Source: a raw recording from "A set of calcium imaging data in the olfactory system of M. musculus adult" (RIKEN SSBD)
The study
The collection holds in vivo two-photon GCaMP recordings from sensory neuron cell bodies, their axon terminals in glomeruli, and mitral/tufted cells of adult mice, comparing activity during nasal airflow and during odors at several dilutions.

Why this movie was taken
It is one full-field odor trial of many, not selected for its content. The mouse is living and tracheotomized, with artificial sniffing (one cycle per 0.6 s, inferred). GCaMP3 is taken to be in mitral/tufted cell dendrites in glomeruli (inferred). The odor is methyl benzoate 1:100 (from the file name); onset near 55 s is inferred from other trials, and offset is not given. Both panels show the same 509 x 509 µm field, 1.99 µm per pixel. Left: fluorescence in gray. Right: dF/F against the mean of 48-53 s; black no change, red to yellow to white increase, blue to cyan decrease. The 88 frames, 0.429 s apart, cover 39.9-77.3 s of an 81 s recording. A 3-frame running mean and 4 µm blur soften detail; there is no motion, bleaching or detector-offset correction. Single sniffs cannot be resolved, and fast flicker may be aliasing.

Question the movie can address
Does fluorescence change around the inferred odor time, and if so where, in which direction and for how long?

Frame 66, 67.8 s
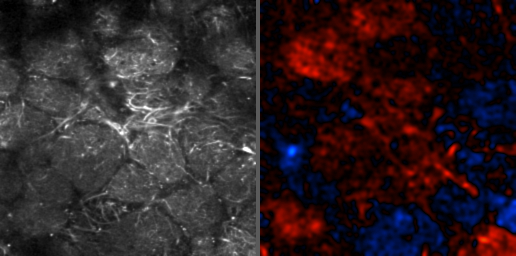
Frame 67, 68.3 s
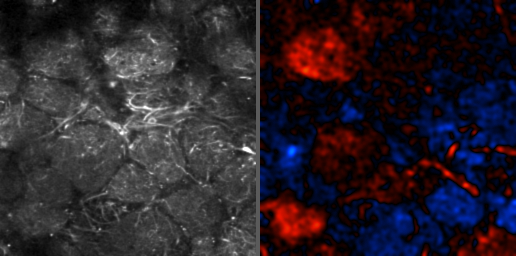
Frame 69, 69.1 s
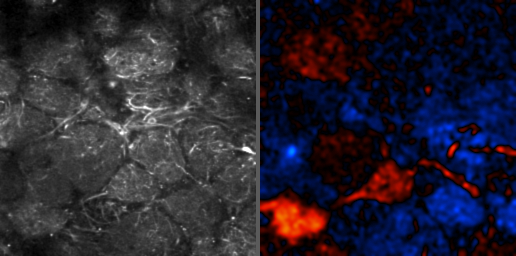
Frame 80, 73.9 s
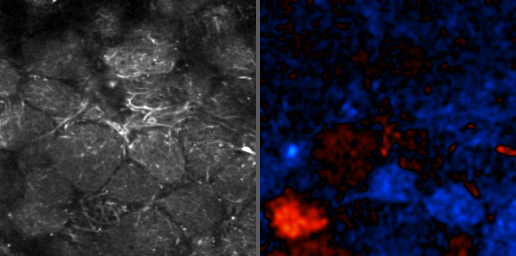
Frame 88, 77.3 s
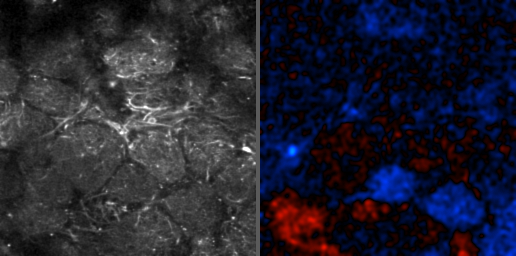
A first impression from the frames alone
Three-phase after-response: collapse, brief restart, then deep undershoot. Seen: the tufts fall nearly to reference at 67.8-68.3 s, refill the whole outline at 68.7-70.0 s, lose it by 71.7 s, and lie clearly below reference from 73.0 s to the end. The tapering extension follows both the rise and the fall. The adjoining rounded glomerulus runs almost opposite: at or slightly below reference during the restart, then weakly above it at 73-76 s. The notes report the restart in two other trials. Inference: rebound, or inhibition that lifts and returns, is more likely than slow indicator decay because the signal reverses twice.

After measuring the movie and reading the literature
Glomerulus briefly restarts after smell, then dims
In three of three repeat trials in one mouse, when the smell apparently ended, one small smell-processing unit in the olfactory bulb fell almost to rest, brightened again for about three seconds, and then stayed dimmer than before the smell.

First, what could not be tested: odor duration did not visibly vary, and there are no airflow-only trials, sensory terminals or blockers. The cause of the restart, and its locking to odor end, are therefore inference.

Mitral and tufted cells carry the output of the olfactory bulb, and their dendrites fill separate glomeruli. The first reader saw one small glomerulus switch off at the end of the odor response, restart, and then dim below its starting level. The pixels agree in three of three trials. In the main movie the core falls from a plateau near +90% to +7% at 67.8 s, rises to +25% at 70.0 s, crosses zero near 72 s and settles at -22%. The restart peaks at 69.9-70.0 s in all three.

It is not drift, bleaching or spill from neighbours, and a monotone decay passed through the 3-frame mean does not rise. Choosing the region from the other two trials gives the same result. The single-trial rise is modest: 15-19 points against pre-odor rises of 7-14, so movie 4 is a near tie. The case rests on identical timing and on neighbours. Subtracting the lower-right glomerulus, which falls straight to about -22%, leaves a bump of about 50 points lasting about 3 s; other neighbours leave 26-35 points, still clearly above pre-odor levels.

Neighbours also change the reading. Of nine odor-excited regions, three undershoot by at least 10% in every trial, so the dimming is not special. Two rise again; only this one does both. The simplest description is a partly shared undershoot with one added burst. Offset events also occur in an upper-left glomerulus that hardly responded to odor (near 68.3 s) and in the lower-left one (69.9-70.9 s). The claimed opposition with the rounded neighbour is weak: a few per cent, and in one trial it never falls below reference.

Release from inhibition fits, but so does a nasal source, including slow odor clearance through glomeruli suppressed at high dose (PMC11908152). Suppression of these dendrites is usually mirrored in their glutamate input (PMC8059884), so a bulb origin should not be assumed. Washout alone does not readily explain the dip.

The nearest known result is PMC3578271: OFF responses in 2% of responding glomerular regions, with offset-locking tested. What remains new is the full sequence in one mitral/tufted glomerulus, which I did not find in the passages read. The source paper could not be opened, and its Fig. S4 may plot these trials. This is a repeatable case of a known kind, in one glomerulus of one mouse.

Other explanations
1. Slow indicator decay, or the 3-frame running mean: a simulated monotone decay passed through the mean shows no rise, and RLneg falls straight through the same frames. The mean blurs the trough and makes it look shallower. <2%.

2. Drift or focus: drift under 0.4 px and neighbours move in different directions. Z drift was not measured directly. Thin red/blue looping filaments may be drift artefacts (inference). <3% for the glomerulus.

3. Spill from neighbours: ring towards the large neighbour +5 to +12% against +21 to +26% inside; the extension goes negative late while lower-left stays at +29 to +50%. <3% as main cause.

4. Sniff aliasing or shared fluctuation: bump survives subtraction of each of four neighbours in 3 of 3 trials. <3%.

5. Odor washout through a non-monotonic dose response, or another nasal origin: mitral/tufted glomeruli suppressed at high dose are known (PMC11908152). Against: washout alone should not give a near-complete dip first. About 40%.

6. Restart timed from odor onset: cannot be excluded, as apparent duration is the same in all trials.

7. Bleaching as the cause of the undershoot: pre-odor whole-field trend is +0.03 to +0.6% per 10 s; late whole-field mean -1.4 to -3.7%. Rejected.

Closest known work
Nearest: PMC3578271 (opened passages). Two-photon imaging in the mouse glomerular layer; OFF responses in 3% of responding juxtaglomerular cells and 2% of 91 responding glomerular regions; offset-locking tested with three durations. Same: calcium rise after odor end. Different: dye-labelled cells and neuropil, not mitral/tufted-specific. Left as new: ON, collapse, restart and undershoot in one mitral/tufted glomerulus, not found in passages read.

PMC11908152 (opened): mitral/tufted glomeruli with non-monotonic dose responses; amplitudes during odor. A possible mechanism, not the same event.

PMC8059884 (opened): glutamate and calcium on mitral/tufted dendrites; suppression usually mirrored in glutamate, which favours an input-level share. No offset restart found.

PMC8127944 (opened): mitral/tufted glomeruli; counts 1 s after a plume because inhibition can give rebound in tufted cells; rebound not separately shown in passages read.

PMC6397952 (opened): some mitral/tufted units respond to concentration decrements; spikes, not glomeruli.

PMC3610170 (opened): apparent offset responses in awake mice could come from sniff bursts; here sniffing is artificial (inferred).

PMC13116878 (opened): basal glomerular activity partly airflow-driven, so undershoot below basal is plausible.

PMC4585128: no match for offset/undershoot words; abstract reports habituation reflecting reduced peripheral input.

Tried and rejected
Measurements against the reading:
- Movie 4's rise (15 points) about equals its largest pre-odor rise (14-15); windowed contrast z only 2.4-4.3.
- The subtracted bump shrinks from about 50 to 26-35 points with neighbours other than RLneg.
- Undershoot is not general: 2 of 9 odor-excited regions end above reference.
- Round neighbour: small amplitude and slow traces; opponent coding not accepted.
- Large left glomerulus also rises slightly, by 2-6 points, at about the same time.

Tried without result:
- Deconvolution with assumed decay of 0.5 or 1.0 s: dip and restart remain, but the depth of the dip depends on the constant.
- Offset-locking by trial jitter: about 0.2 s jitter at 0.43 s sampling, undecidable.
- Pixel map of the trough-to-peak rise: reliability 0.32-0.43, not interpreted.

Rejected as causes: drift, duplicates, saturation; spill; running mean.

